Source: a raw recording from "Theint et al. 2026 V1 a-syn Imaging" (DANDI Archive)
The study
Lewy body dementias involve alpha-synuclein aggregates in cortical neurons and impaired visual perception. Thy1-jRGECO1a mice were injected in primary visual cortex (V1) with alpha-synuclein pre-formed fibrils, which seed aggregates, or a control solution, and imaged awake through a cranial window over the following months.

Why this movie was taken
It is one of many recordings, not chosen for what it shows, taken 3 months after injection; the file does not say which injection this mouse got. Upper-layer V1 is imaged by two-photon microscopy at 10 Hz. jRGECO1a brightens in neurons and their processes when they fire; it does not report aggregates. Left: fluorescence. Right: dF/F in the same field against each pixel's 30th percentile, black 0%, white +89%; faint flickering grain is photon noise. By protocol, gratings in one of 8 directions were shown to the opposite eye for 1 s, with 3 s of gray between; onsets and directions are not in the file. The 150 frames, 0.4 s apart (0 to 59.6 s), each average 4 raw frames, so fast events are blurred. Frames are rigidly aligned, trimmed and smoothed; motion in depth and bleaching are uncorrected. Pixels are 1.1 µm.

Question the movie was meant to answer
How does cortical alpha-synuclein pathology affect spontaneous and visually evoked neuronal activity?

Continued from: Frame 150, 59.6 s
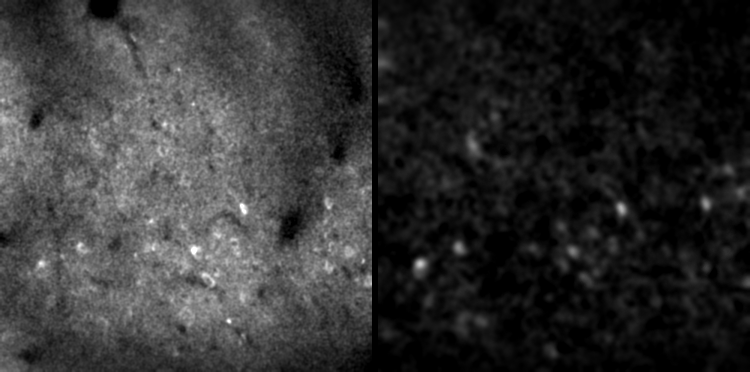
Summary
Pyramidal-type neurons in V1 fire sparsely, in small sets that keep changing, while the neuropil they share beats with the stimulus cycle. Averaged over cycles, the neuropil rises by about 8% of baseline once every 4.0 s, peaking 2.4 to 3.6 s into each 4 s block from the first cycle (2.8 s) to the last (58.8 s, the largest). Bursts begin about twice as often per frame during this rise as outside it. Two cells return every 16 s, or four cycles: a central one at 6.8, 22.8, 38.8 and 54.8 s, and a far one at 10.8, 26.8, 42.8 and 58.8 s.

Other firing ignores the cycle: a cell beside a small vessel at 36.4 s, and a vessel-side neuron that stays bright from 49.2 to 53.6 s. Near-silence (14.0, 25.6, 29.2, 44.0 to 45.2, 57.6 s) separates many episodes. In these lines the indicator halves in 0.1 to 0.2 s (PMC6181368), so signals lasting a second or more imply continued spiking.

Focus was clearly lost near 12, 23.2 to 24.8, 38.4 to 39.2, 48.4 and 58.0 s; weak rises then are doubtful.

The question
This movie does not show whether pathology alters activity. Aggregates are invisible, the injection is unknown, and no control comparison can be made. In another model, striatal fibril seeding raised spontaneous activity and whisking responses in somatosensory cortex after nine months (PMC8643497); one field at 3 months cannot test that here.

It does show that visual responses are very probably present. The 4.0 s rhythm is far stronger than random slow fluctuation would give, and it matches the known grating interval. Across neurons, activity patterns during the neuropil rise resemble each other more at 16 s separations than shuffled trials do (p about 0.03), but not in the first half of each cycle. This mouse's second 3-month recording and its 6-month recording repeat more clearly, at 16 and 32 s. A fixed order of eight directions would explain this, with opposite directions of one orientation 16 s apart; that order is inferred, not recorded.

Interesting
1. The neuropil answers nearly every cycle, while most somata respond to only some. In other mouse V1 work, neuropil responses to gratings were also more reliable than those of neighbouring cells (PMC5519560). The rhythm is sure; a small contribution from stimulus-locked movement is not excluded, although overall sharpness does not follow the neuropil. Test: stimulus log, wheel and pupil records, and an activity-independent fluorophore alongside.

2. Adjacent neurons diverge (1.2 to 4.0, 20.4 to 21.6, 34.0 to 36.4 s), while the 39.6 s pair rose together. The salt-and-pepper mix of orientation preference in mouse V1 (PMC5519560), or different local inputs, could explain this. Divergence is fairly sure, its cause is not. Test: tuning curves and motion-corrected pairwise correlations against distance.

3. A tiny spot low in the field, and several others, stay bright in raw fluorescence throughout, dimming mainly when focus is lost. They could be lysosomal jRGECO1a, known to be bright and poorly responsive (PMC4846379) and present in Thy1 lines (PMC6181368), or autofluorescent lipofuscin; they should not be read as aggregates. Steadiness is sure, identity is a guess. Test: spectral imaging, then LAMP1 and phospho-synuclein staining in matched tissue.

